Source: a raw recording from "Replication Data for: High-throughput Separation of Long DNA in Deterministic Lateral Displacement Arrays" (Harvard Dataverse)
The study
The authors drive purified, dye-stained DNA by pressure through PDMS micropillar arrays and measure its sideways position at inlet and outlet, varying DNA length, concentration, flow speed and array design. There are no cells or enzymes.

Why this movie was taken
It is one of a set comparing two devices with different row shifts (1/50 in device 1, 1/20 in device 2) over several pressures. This one shows the inlet region of device 2 at a listed 500 mbar, mean speed in the gaps about 4100 µm/s. The sample is phage T4 DNA (166 kbp), 2.3 µg/mL, in 0.9x TE with Pluronic, fed in along one side next to DNA-free buffer. Grey is widefield fluorescence of intercalating YOYO dye; pillars (pitch about 12 µm, gaps 2.24 µm) are unstained. Flow is inferred to run bottom to top. 40x, about 0.4 µm/pixel (inferred). The 220 consecutive frames, 51.7 ms apart with 50 ms exposure, cover 24.27 to 35.60 s of a 60 s recording; flow start is unknown. Moving DNA is motion-blurred and apparent pattern motion may be aliased. Frames are lightly smoothed at one fixed contrast, gamma 0.7; brightness is not comparable between movies.

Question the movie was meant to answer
Where across the array does the DNA enter at this pressure, as a reference for its position at the outlet?

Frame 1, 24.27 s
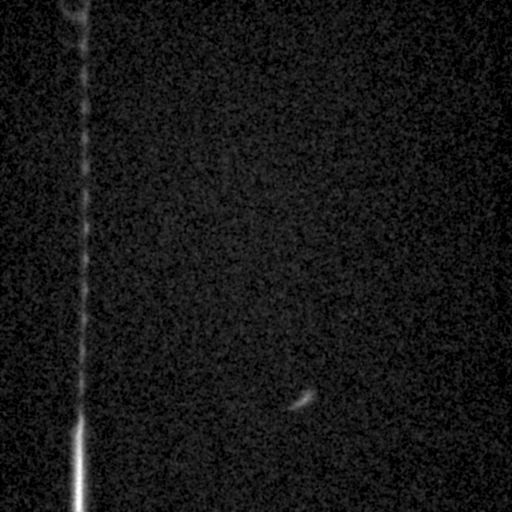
Long phage DNA is being carried by pressure-driven flow into a field of micropillars, with no cells or enzymes involved. YOYO intercalates along each T4 molecule and makes it fluoresce. At rest the 166-kbp chain coils to a few micrometres, about the gap width, but its contour exceeds 50 µm, so shear in the gaps can strongly stretch it. In deterministic lateral displacement, coils larger than a critical size are bumped sideways along the tilted pillar rows, while smaller ones zigzag with the flow. Stretching or interaction between chains could alter that effective size. This recording fixes the starting position for measuring displacement at the outlet.

The DNA already enters as one narrow stream near one side, leaving the neighbouring buffer largely dark. Its bright band tapers and dims at the first pillar row, as expected if molecules accelerate there. Inside, the stream is beaded at the pillar pitch, with the beads lying mostly between rows, so DNA lingers there and rushes through the gaps. At this speed a molecule can cross most of the field in one exposure, so the line averages many chains. A faint arc downstream curves round the upstream face of one pillar, away from the buffer; that DNA is either caught there or turning aside into the next gap. A bright crescent sits at the mouth of a first-row gap deep in the buffer, where no DNA is flowing, so it is probably stuck.

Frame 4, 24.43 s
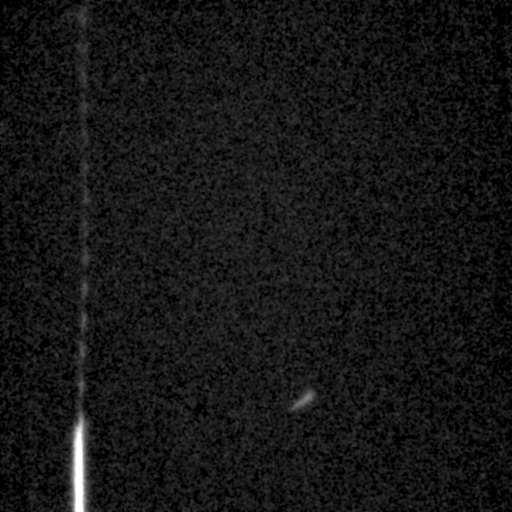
The DNA supply through the inlet is uneven, while its entry lane stays fixed. The incoming band first weakens, then by 24.43 s brightens along its whole visible length, while the line inside the array fades, most of all farthest downstream. This order suggests that a DNA-poor stretch is being carried through the pillars as a richer parcel reaches the first row, which fits the inferred flow direction. So few long chains pass during one exposure, probably some tens, that chance arrivals alone could make such parcels; blurred molecules cannot be counted here. Photobleaching would not explain the recovery upstream.

The beads keep their places as they dim, supporting the idea that pillar geometry sets where DNA fluorescence accumulates. The crescent outside the stream also stays put, as expected for DNA snagged on or adsorbed to a pillar. The downstream arc has all but vanished, so its DNA was probably passing around the pillar rather than firmly caught.

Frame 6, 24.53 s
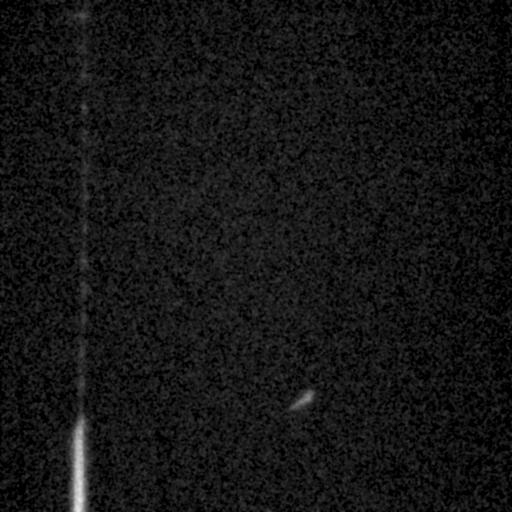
The DNA-rich parcel that had reached the first pillars is flushed through the array within about a tenth of a second, and poorer supply follows it. The beaded line brightens along nearly its whole length as the incoming band dims, then fades again while the band stays weaker. This bears out the earlier reading that parcels travel from inlet to outlet, and it suggests that DNA covers most of the visible array in roughly one exposure, although sampling this coarse could alias the order.

The DNA keeps the same entry lane whether supply is rich or poor, so at this pressure the fluctuation mainly affects how much enters, not where. The beads reappear at pillar spacing, as geometry-controlled residence predicts. A faint crosswise streak appears far downstream, perhaps DNA briefly deflected or held at a pillar. The crescent outside the stream is unchanged, so it is not being refreshed by the passing parcel and is probably stuck DNA.

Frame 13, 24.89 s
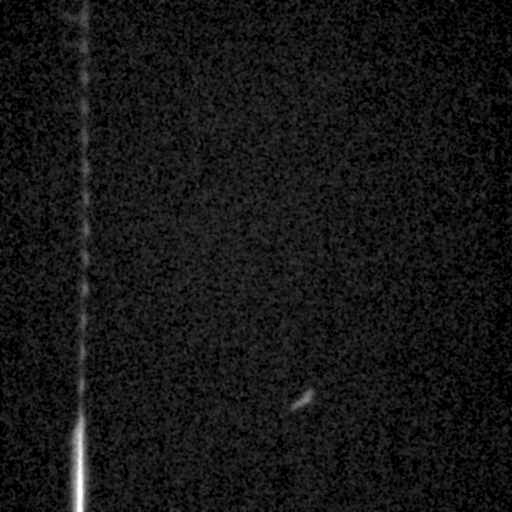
The DNA supply jumps up and down from frame to frame, showing that the earlier lean stretch was temporary. The incoming band is fuller near 24.63 and 24.74 s, weak at 24.79 s and rich again at 24.84 s; one frame after that last surge, at 24.89 s, the beads brighten along the whole array. Parcels carried through in sequence would produce this, although single-frame steps are too coarse to follow a front.

The DNA is also uneven across the stream. At 24.89 s a dense core lies toward the buffer side, with a dimmer shoulder on the other, an unevenness expected when only some tens of chains share the lane. Even so, the stream enters through the same gap. It then shifts about 2 µm toward the buffer over the first five or six rows and runs nearly straight. The pillar columns on either side lean the same way by about as much, so the DNA is staying between the same two columns. This path alone cannot separate bumping from zigzag motion, since a zigzagging chain also keeps its column for many of the 20 rows in each period.

The faint crosswise DNA downstream recurs as a hook round the same pillar. The crescent remains in place.

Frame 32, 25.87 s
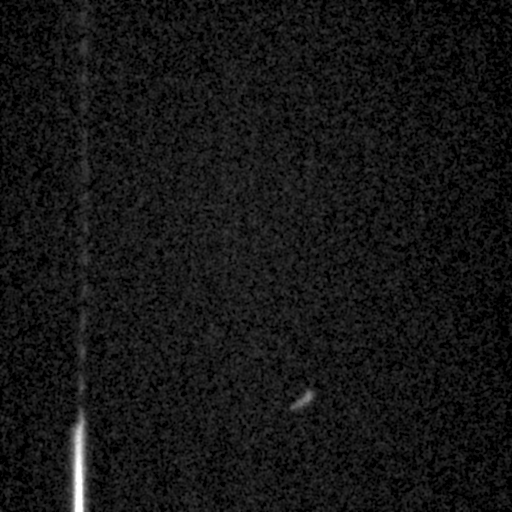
The DNA supply keeps flickering over most of a second, without settling into a rich or lean phase. The beaded stream is bright at 25.05 and 25.10 s, at 25.30 s, around 25.46 s and again at 25.82 s, with poorer frames between. The incoming band dips modestly from about 25.56 to 25.72 s. Only in the last frame, at 25.87 s, does the whole stream among the pillars fall to about 60% of its usual brightness, with a denser band already upstream of it. The crescent of probably adsorbed DNA keeps its brightness, so a general loss of fluorescence does not explain the fading.

The lopsided core has given way to a more even one spanning most of the stream's width, so the unevenness belongs to the particular chains passing rather than to a fixed feature of the feed. The entry lane holds even so.

The downstream hook varies at one site and is faint when the stream is faint, which fits chains passing around that pillar better than DNA firmly held there.

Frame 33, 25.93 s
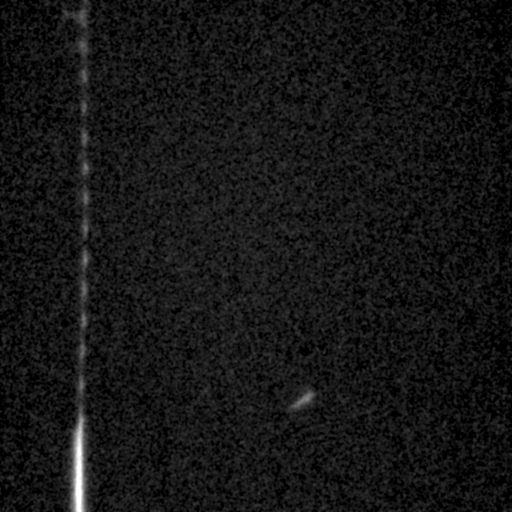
The DNA-rich parcel that was waiting at the inlet has now swept through the pillars, as the last note predicted. Within one frame, the whole depleted stream refills with regular beads at the pillar pitch, while the incoming band is back near its usual level. Such abrupt refilling fits transport by flow that carries DNA across these rows in less than one exposure, so its front cannot be followed. Beads in the middle rows outshine those just inside the array, perhaps because the densest part has already moved downstream.

The refilled line also shows the entry path well: the DNA shifts about 2 to 3 µm from the incoming lane toward the buffer side by mid-array, then runs straight or slightly back. The neighbouring pillar columns lean toward the buffer too, so through these rows the stream keeps to the gap it entered.

The faint downstream hook returns with the stream, favouring DNA passing around that pillar. The isolated crescent stays anchored and unchanged.

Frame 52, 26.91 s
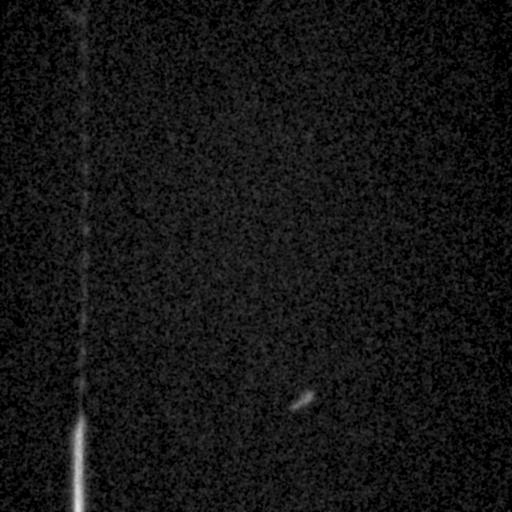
The DNA supply continues to vary from one frame to the next, with no lasting rich phase. The incoming band is full in many frames up to 26.70 s, but the stream among the pillars repeatedly thins and recovers, dropping clearly at 26.29 s and refilling at 26.34 s. The band is weak at 26.75 s, recovers by 26.86 s and weakens again at 26.91 s, when the whole stream falls to about half its usual brightness. Each exposure samples mostly new DNA, so a run of fuller frames does not require one long concentrated stretch or clustering of chains; independent arrivals suffice.

The entry lane holds throughout, and the remaining faint beads keep their places and slight shift toward the buffer side. The inlet reference thus appears insensitive to how much DNA enters.

The downstream hook remains faintly visible as its stream nearly disappears. A few chains turning around that pillar could produce this as well as loosely lodged ones. The isolated crescent persists, confirming that the fading is local to the stream.

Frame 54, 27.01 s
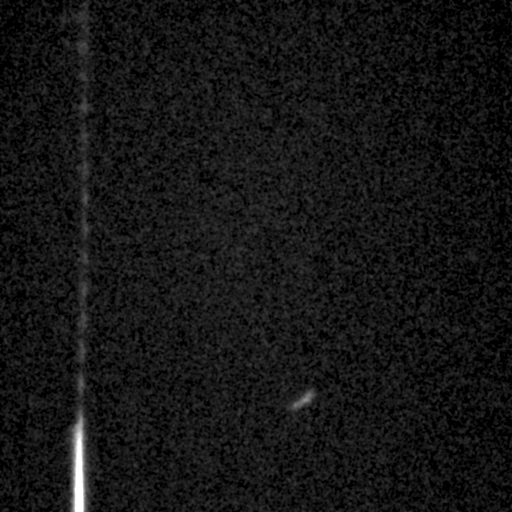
A new DNA-rich parcel is arriving at the inlet. The incoming band is only slightly stronger at 26.96 s, then rises to about 15 to 20% above its usual level by 27.01 s, while the stream among the pillars climbs from roughly 70% back to average. DNA reaches the rows about one frame after it shows in the band. It covers the approach at about 1.2 mm/s, faster than if the whole 12-µm pitch were open, because feed channels divided by walls, about one per two pillar columns, narrow the flow upstream. Inside the array, gap and centre-line speeds are several-fold higher, so a parcel crosses the visible rows in a fraction of an exposure and appears in most of them together.

The parcel keeps the same entry lane. At the first row its tip is lopsided, reaching farthest on the buffer side, where the gap lies; the other side of the band runs against the end of its channel or a pillar. The downstream hook is faint and little changed in both frames, and the isolated crescent persists.

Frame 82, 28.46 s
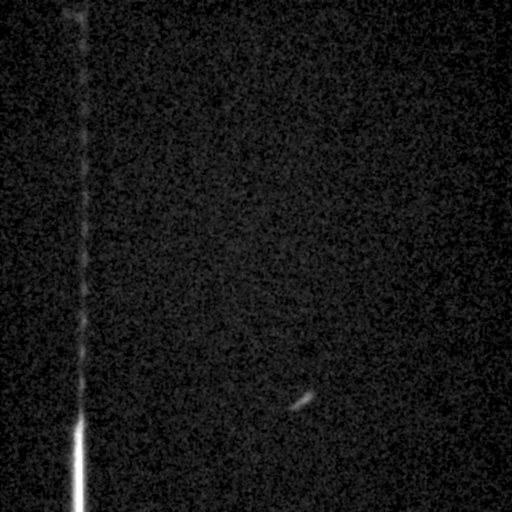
The DNA supply keeps varying sharply, without the array filling or clogging. The parcel at 27.01 s fills the whole beaded stream at 27.06 s, to about one and a half times its usual brightness. The incoming band is weak at 27.27 s, and further single-frame surges run through the pillars at 27.48 and 27.58 s, at 27.89 s and at 28.20 s, with poorer frames between. By 28.46 s the band is dense but the stream has dimmed in the farther rows. No regular rhythm appears.

The band's tip leans toward the buffer side whether supply is rich or poor, which supports steering by fixed device structure rather than a quirk of one parcel. The entry lane is unchanged.

The downstream hook becomes very clear at 27.53 s and again at 28.15 s, when it opens into a bright U wrapping the upstream face of one pillar. Neither frame has an unusually bright stream, so a few chains can evidently take the far side of that pillar independently of total supply. That is what zigzagging molecules would do as they cross into the next gap away from the buffer, though brief retention on the pillar is possible. The isolated crescent persists.

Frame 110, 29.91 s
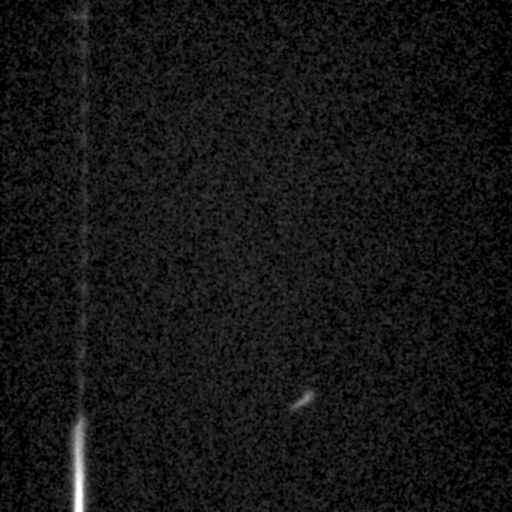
The DNA supply stays near or above its usual level for another second or so, then thins, and by 29.91 s a new parcel is probably entering behind the gap. The incoming band is dense at 28.51 s and densest at 29.18 s, and one frame after that the stream brightens, most in the middle and far rows. The band is ordinary at 29.44 s and full again near 29.60 to 29.65 s, when the beads are bright too. At 29.81 s it weakens. At 29.91 s it is of normal brightness upstream but dim toward the first pillars, and the array falls to about half its usual brightness. At roughly 1.2 mm/s, DNA moves about 60 µm during one exposure, more than the visible length of the approach, so this gradient could be a sharp parcel edge smeared by blur.

Even the depleted stream keeps its lane and its lean into the gap on the buffer side. The entry position therefore remains a stable reference.

The downstream hook varies from frame to frame, distinct at 29.18 s but faint at 29.65 s although the stream is then well supplied, so its brightness depends on which chains turn aside as well as on supply. The isolated crescent remains anchored.

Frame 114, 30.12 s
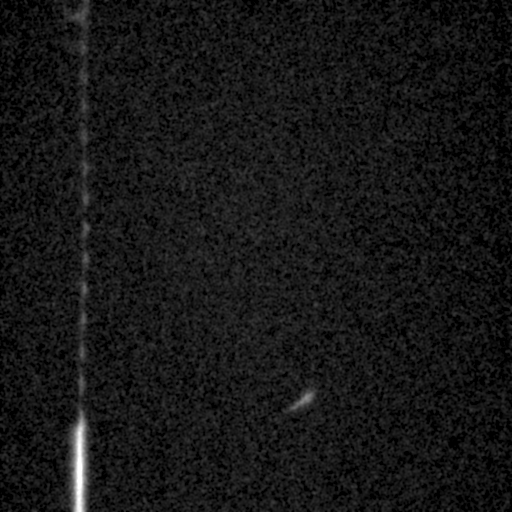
The parcel entering at 29.91 s does reach the pillars: within one frame the approach fills and the beads brighten along most of the array, supporting my reading of that gradient as an arriving parcel edge. It is brief. By 30.01 s the band and stream are weaker again, and a further supply strengthens the band from 30.06 s and restores the beads by 30.12 s. At the approach speed, DNA moves farther in one frame than the visible inlet is long, so each frame brings mostly new chains. Two surges three frames apart are therefore no more than two favourable draws, and their interval need not reflect a repeating spacing in the feed.

The entry lane holds through both surges.

The downstream hook is clear at 29.96 and 30.01 s, nearly vanishes at 30.06 s and returns at 30.12 s. Such rapid reversals argue against lodged chains; passing DNA detouring around that pillar fits better. The isolated crescent stays anchored and unchanged.

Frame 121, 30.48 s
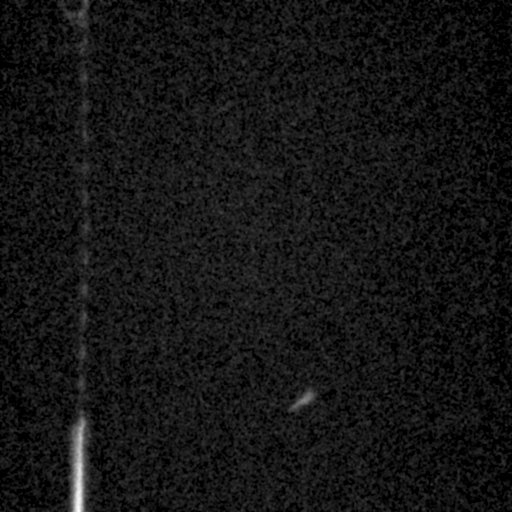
The DNA supply dips, recovers and thins again within about 0.36 s. The stream among the pillars is weak at 30.22 s while the incoming band is near its usual level. The beads recover by 30.32 s, the band reaches a peak at 30.38 s, and one frame later, at 30.43 s, the stream is brightest while the band slackens upstream. By 30.48 s both are poorer and the array is down to roughly half to two-thirds, as expected if the leaner fluid has followed the surge into the pillars.

The thinned band is again lopsided near the first pillars: a denser core runs along the buffer side into the same gap, with a dimmer shoulder beside it. The entry lane is unchanged.

The downstream hook is distinct at 30.48 s although nearby DNA has thinned. A few chains taking the far side of that pillar would explain this; one frame cannot show whether any of them were delayed. The isolated crescent stays anchored with no reliable change in shape.

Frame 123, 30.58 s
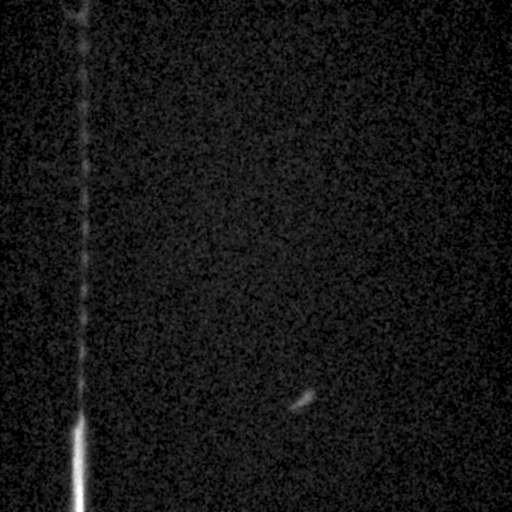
A new DNA-rich parcel arrives and moves into the pillars, ending the short lean spell. The incoming band fills along its length by 30.53 s while the array is still poor, and by 30.58 s the beads have brightened through most rows. That one-frame lag is the time DNA needs to clear the approach; the rows then fill almost together, because the flow crosses them in well under one exposure.

The densest DNA near the first row now lies on the side away from the buffer, the reverse of 30.48 s, yet the tip still slants into the same buffer-side gap. DNA is therefore distributed unevenly within the lane, but fixed structure at the entrance probably steers it into that gap whichever side is richer. The entry position stays unchanged.

The downstream hook fades with the lean array at 30.53 s and returns as the stream refills, consistent with DNA passing around that pillar. The isolated crescent stays anchored.

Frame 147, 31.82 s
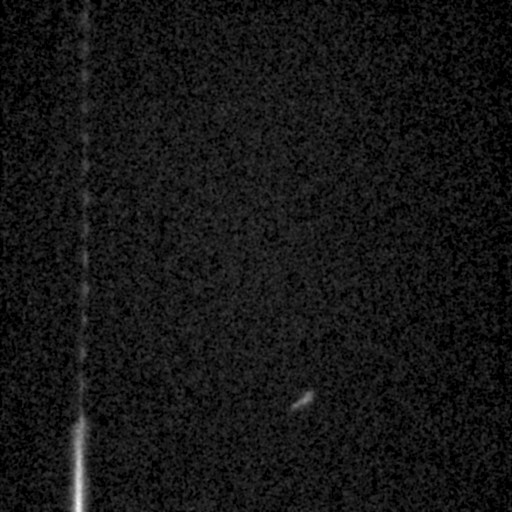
The DNA supply swings between rich and poor frames for more than a second and ends lean. Full beaded streams appear at 30.79 and 30.89 s, each after a dense incoming band and each followed at once by a thinner frame. The band is conspicuously weak near the pillars at 31.36 s and again at 31.62 s, full near 31.67 to 31.72 s, and weak at 31.82 s, when all the rows fall to about two-thirds or three-quarters of their usual brightness. The band is then brighter upstream than beside the pillars, so another parcel may be entering.

The thinned band at 31.82 s has a narrow central core with dim shoulders on both sides, unlike the lopsided profiles at 30.48 and 30.58 s. Its tip still leads into the same gap on the buffer side, so the device layout, rather than how DNA is distributed across the lane, probably sets this path.

The downstream hook comes and goes, bright at 31.51 s and nearly absent at 31.82 s, as expected if it appears only while chains are turning around that pillar. The anchored crescent is unchanged.

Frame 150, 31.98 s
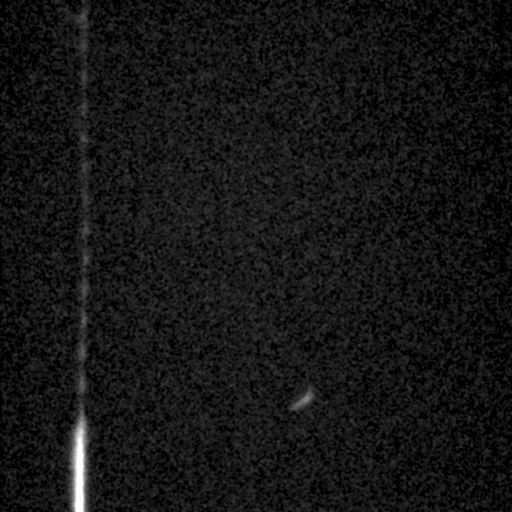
The DNA supply recovers in two closely spaced surges, so the parcel suspected upstream at 31.82 s did arrive. The approach fills by 31.88 s while the array is still poor. At 31.93 s the band slackens as the beads brighten along most rows, and by 31.98 s a denser parcel fills the approach. The beads in the first rows are now clearer than those farther on, as expected if new DNA is entering while the previous surge leaves. The two surges are only two frames apart, and each frame holds mostly new DNA, so their spacing says nothing reliable about patches in the feed.

The lane and the slant into the buffer-side gap hold even in this very dense parcel.

The downstream hook is clearest at 31.93 s, with the passing beads, and faint both before and after. It therefore rises and falls with DNA moving through, with no sign that chains stay behind. The isolated crescent stays anchored.

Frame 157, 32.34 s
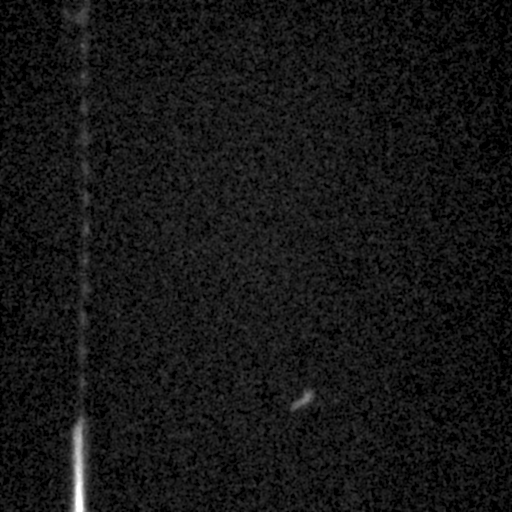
The dense DNA parcel at the inlet sweeps into the pillars, and a fair supply follows before poorer fluid reaches the first row. One frame after the approach filled, the beads brighten along the whole array (32.03 s), matching the expected lag. The incoming band then stays near its usual level through 32.29 s. By 32.34 s it has faded next to the pillars and the nearest beads are weak, while those farther on remain clearer, so the tail of the previous supply is probably still leaving. The brighter upstream end may be another parcel entering.

The thinned band is densest away from the buffer, with a dim shoulder on the buffer side, yet its tip still slants into the same gap, again favouring steering by a fixed structure.

The downstream hook is modest at 32.03 s although the stream is very rich, and stronger at 32.19 and 32.34 s. Its DNA therefore does not simply scale with total supply; which chains happen to turn around that pillar matters too. The isolated crescent stays anchored.

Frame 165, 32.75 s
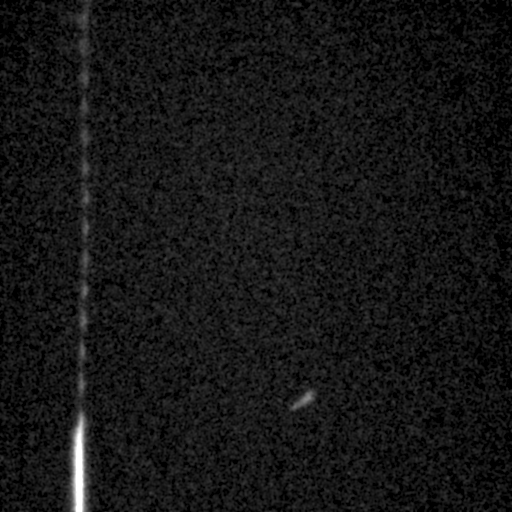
The parcel suspected upstream at 32.34 s reaches the pillars, and after a patchy spell a second surge refills the array. By 32.39 s DNA fills the lower approach and the beads brighten through all rows. The stream is rich again at 32.50 s, then at 32.55 s its far rows drop to about half while the near ones stay ordinary. The incoming band is weak at 32.60 s. By 32.70 s the near beads are clear and the far rows dim, and one frame later the beads are bright through most rows behind a dense band. The repeated order, band first and pillars one frame later, supports the inferred flow direction, although no single front can be tracked.

The tip narrows into the same buffer-side gap in both lean and rich frames, so the inlet reference holds.

The downstream hook is faint at 32.75 s although the stream is well supplied, so the share of DNA turning around that pillar varies by chance. The isolated crescent stays anchored and unchanged.

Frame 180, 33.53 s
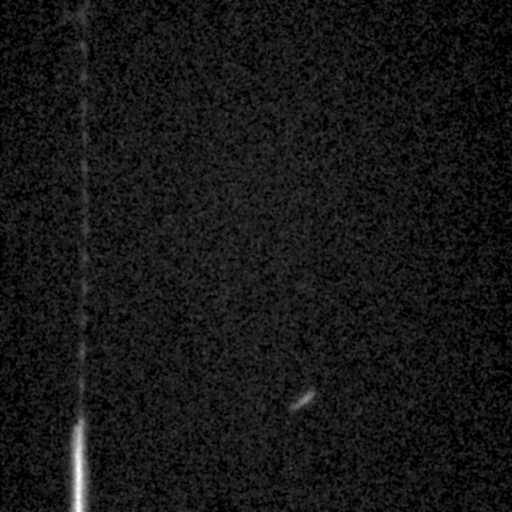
The strongest DNA surge so far passes through the pillars, and the supply later thins. At 32.96 s the incoming band is dense and the whole beaded stream reaches between one and a half and nearly twice its usual brightness, only to return to average in the next frame. A very dense band at 33.12 to 33.17 s is followed by another strong filling of all rows at 33.22 s. After 33.3 s the frames are more ordinary, and by 33.53 s the rows beyond the first few have fallen to about 60 to 70%.

This thinning exposes the entry path. The shoulder away from the buffer ends abruptly, while a small patch of DNA sits just beyond it on the buffer side, before the stream narrows into its usual gap. That step is what DNA slowing against a wall and slipping around one side would produce; it lies where the feed channel meets the first pillars. The inlet reference holds.

The downstream hook is clear at 33.17 and 33.22 s, as the rich DNA passes, and faint afterwards, consistent with chains passing around that pillar. The isolated crescent stays anchored.

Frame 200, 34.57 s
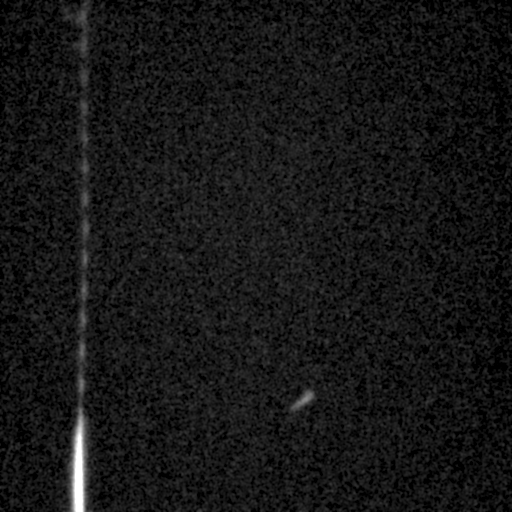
The DNA supply fluctuates for a second and ends with a very dense parcel at the inlet. The beads are clear along much of the array at 33.89 s; at 34.05 s the near rows have thinned, at 34.20 s all rows are richly supplied, and from 34.26 to 34.41 s the stream is weak. It recovers at 34.46 s, and after one poorer frame the incoming band is far brighter at 34.57 s, with the beads bright through most rows.

This rich parcel is no wider than the lean band at 33.53 s, so its extra DNA is packed into the lane's core rather than spreading into the buffer. It tapers smoothly into the usual gap. The abrupt step at the lane's outer shoulder is therefore not constant; it probably shows only when enough DNA rides in the shoulder away from the buffer.

The downstream hook is clearest at 34.41 and 34.46 s, first with a weak stream and then with a recovering one. Faint DNA also reaches across about one pitch upstream of it at 33.89 s, so some chains may begin turning aside one pillar earlier. The isolated crescent stays anchored.

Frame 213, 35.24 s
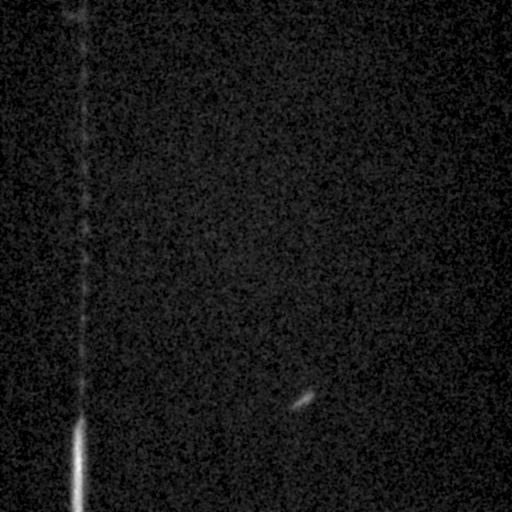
The DNA supply alternates between full and poorer frames, then thins. Bright beads fill most of the array at 34.82 s, 34.93 s and, most evenly, 35.19 s, with thinner streams at 34.77, 34.98 and 35.03 s. The incoming band is dense at 35.13 s, one frame before that last filling. By 35.24 s the band has dulled and the near and middle rows shrink to faint, separate beads while the farthest rows still carry DNA, probably the tail of the surge leaving. The beads keep their sites while the links between them nearly vanish. That fits the idea that DNA moves slowest between rows and fastest through gaps, so the links sink into background first.

The shoulder away from the buffer ends in a blunt step at 34.67 s even though the parcel is rich, supporting my suggestion that the step depends on DNA riding in that shoulder rather than on scarcity. In the thinned band the densest DNA lies on that side with a dim shoulder toward the buffer, yet its tip still slants into the usual gap. Surges and cross-stream unevenness therefore leave the inlet reference essentially unchanged.

The downstream hook is visible at 35.13 s and at 35.24 s, fitting DNA turning around that pillar in each batch. The isolated crescent stays anchored.

